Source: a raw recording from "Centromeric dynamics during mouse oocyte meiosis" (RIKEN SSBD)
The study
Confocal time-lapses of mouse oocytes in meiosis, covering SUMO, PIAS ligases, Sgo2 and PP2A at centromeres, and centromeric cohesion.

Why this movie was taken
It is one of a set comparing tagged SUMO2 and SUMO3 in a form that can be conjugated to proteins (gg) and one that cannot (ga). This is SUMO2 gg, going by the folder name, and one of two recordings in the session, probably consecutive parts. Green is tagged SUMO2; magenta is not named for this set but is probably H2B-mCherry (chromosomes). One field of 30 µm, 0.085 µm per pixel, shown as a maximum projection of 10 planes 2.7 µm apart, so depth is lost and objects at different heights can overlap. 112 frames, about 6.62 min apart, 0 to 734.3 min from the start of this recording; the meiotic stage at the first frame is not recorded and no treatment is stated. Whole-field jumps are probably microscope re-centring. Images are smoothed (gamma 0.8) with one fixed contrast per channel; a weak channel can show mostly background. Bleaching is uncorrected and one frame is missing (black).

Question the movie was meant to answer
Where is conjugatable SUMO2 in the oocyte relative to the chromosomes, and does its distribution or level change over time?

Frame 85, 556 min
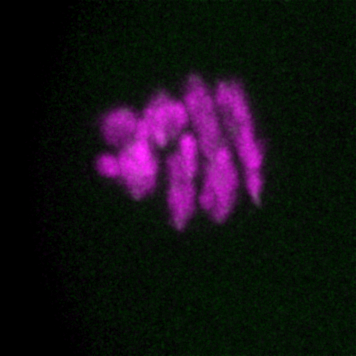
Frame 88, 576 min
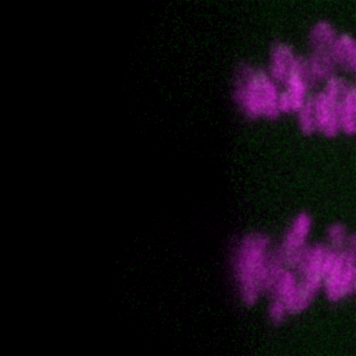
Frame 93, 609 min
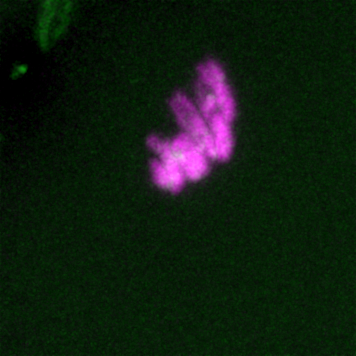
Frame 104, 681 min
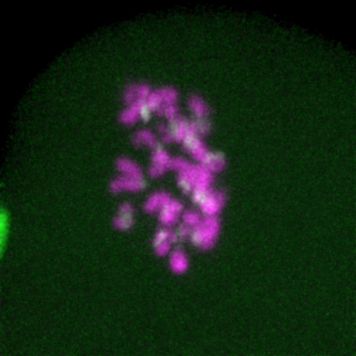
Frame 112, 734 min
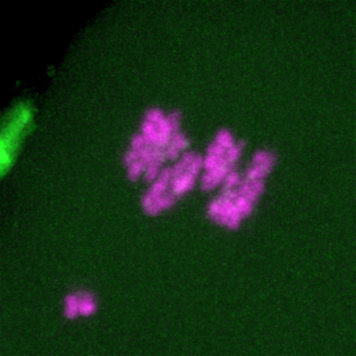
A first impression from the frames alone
The meiotic midzone becomes a long-lived SUMO2-rich body, the brightest SUMO2 structure in the movie. Seen: SUMO2 forms a faint band between the sets (589 min), then two converging stripes (609 min), then a dimmer lobe with an intense focus (648-668 min). It ends as an elongated body at the cell edge (708-734 min). It stays bright while SUMO2 leaves the chromosomes. Known: the mouse oocyte midbody persists between egg and polar body, and other work describes cap-like structure and local translation there. Fixed oocytes reportedly lacked SUMO-2/3 in the anaphase I midzone. Inference: SUMO2 could be conjugated to midbody proteins, trapped in dense material, or translated there from tagged mRNA. The one ga oocyte showed only a faint midbody-like signal, which favours conjugation, but its division was abnormal. The body was partly out of view, so its identity is probable, not proven.

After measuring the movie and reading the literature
SUMO2 brightens at the oocyte's presumed midbody
In both mouse oocytes (2 of 2) filmed through the first meiotic division with conjugatable tagged SUMO2, a chromatin-free body at the egg/polar-body junction, probably the midbody, became much brighter than the chromosomes about an hour after they separated; whether SUMO2 is chemically attached to proteins there is untested.

Missing tests first. No movie has a midbody marker, no normally dividing SUMO2-ga oocyte was available, and no SUMO inhibitor was used. Identity is therefore inferred and the cause is untested.

What is seen. In 2 of 2 conjugatable-SUMO2 oocytes that divide in view, chromatin-free green signal appears between the separated chromosome sets 13-20 min after anaphase, then sits at the furrow. It is weak, 1.5-3.9 times cytoplasm, and dimmer than the chromosomes for about 50 min. Then it rises steeply at the same delay in both: main movie 3.0 to 11.6 times cytoplasm between +53 and +73 min, L21 3.3 to 12.7 between +46 and +66. It becomes 1.5-5.7 times brighter than the chromosomes. In L21 it is entirely in view as a 6-7 um ring with a dark lumen. In the main movie chromosomal SUMO2 falls about threefold by 734 min while the body stays bright. L21 shows the same contrast up to frame 89, then the body is lost from view.

Could the images have made it? The maximum projection hides depth, and the main-movie body is usually cut by the field edge, so part of its rise may be framing. The L21 rise cannot be explained so: the ring is in view while cytoplasm and chromosomes barely change. Clipping only understates the peak. Later dips in L21 are probably focus or framing.

Conjugation. The single SUMO2-ga oocyte has a visible neck, but its signal exceeds random cytoplasm in only 1 of 11 frames and falls to 0.5-1.0 times cytoplasm at +60 to +79 min. This favours a need for conjugation over passive trapping or local translation of tagged mRNA. It is one near-symmetric division with bright cytoplasm and a fading neck, so a failing structure could give the same result. The SUMO3-ga movie is too noisy to count.

Literature. SUMO at the midbody is known in somatic cells (PMC7390632), and the mouse oocyte midbody has a ring and cap (PMC10654508). Fixed mouse oocytes showed SUMO-2/3 only on chromosomes at anaphase I (PMC11496499), which speaks against the weak early band but did not examine late telophase. What remains new is the oocyte, the ring and the hour's delay. The source paper could not be opened, so novelty is provisional.

Verdict. The observation holds in 2 of 2 divisions. Midbody identity is likely (about 90%); covalent conjugation is plausible (about 60%). Endogenous SUMO-2/3 with MKLP1 at 60-90 min after anaphase would decide most of it.

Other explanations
(1) Tagged SUMO2 made locally from injected mRNA and trapped behind the midbody cap, about 15%. FOR: the oocyte midbody is translationally active and its cap retains nascent protein. AGAINST: no rise in the ga oocyte, whose mRNA is presumably similar; no clear H2B-mCherry excess. (2) Non-covalent trapping or aggregation of over-expressed SUMO2 in dense midbody material, about 20%. FOR: tagged protein rises through the movies; no endogenous stain. AGAINST: ga result, with the limits above; same timing in 2 of 2. (3) Polar-body fragment or debris, about 5%. FOR: at the cell edge, with bright specks outside the cell at main frames 93-94. AGAINST: midzone origin in 2 of 2, no chromatin, and polar-body cytoplasm at main frame 91 is as dim as the egg's. (4) Projection, display or framing artefact, under 3% for the rise in L21; it may contribute in the main movie, where the body enters and leaves the field. Fixed contrast: over the L21 rise, cytoplasm changes 66 to 77 and mean chromosome signal 158 to 141 while body p99 goes 216 to over 1000.

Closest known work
PMC7390632 (opened), nearest for SUMO: states, citing earlier work, that SUMO accumulates at the midbody in cytokinesis, and shows KIF4A SUMOylation promotes abscission. Same place and modifier; human somatic cells. PMC10654508 (opened), nearest for the structure: mouse oocyte midbody ring and cap, translationally active; no SUMO result in the passages read. PMC11496499 (opened): fixed mouse oocytes, SUMO-2/3 only on chromosomes at anaphase I; late telophase not among its listed stages, so it conflicts only with the weak early band. PMC6679583 (opened): SUMO and GEI-17 needed for BUB-1 between segregating chromosomes in C. elegans oocytes; a worm, early anaphase. PMC13689505 (opened by keyword): midbody-remnant review, no SUMO passage returned. PMC8629431 (opened): no SUMO passage. Left as new: the mouse oocyte, the ring shape and the delay of about an hour.

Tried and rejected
First body/chromosome ratio had the body leaking into the chromosome mask; redone. First ga figures (1.2-1.7x) used wide boxes that included cytoplasm, and so overstated the neck; with tight boxes and a random-box control it exceeds the random 95th percentile in only 1 of 11 frames (frame 59, 1.60 against 1.51). The first reader's 'faint midbody-like signal' in ga is thus a visible shape, barely above chance in intensity. The positive control for this statistic is the gg body, found at 3-13x. L5 rejected as a control: maxima are noise and frame edges. L21 dimming at frames 85-87 rejected as disassembly, since it returns. SUMO3-gg L16 not opened (limit of five).

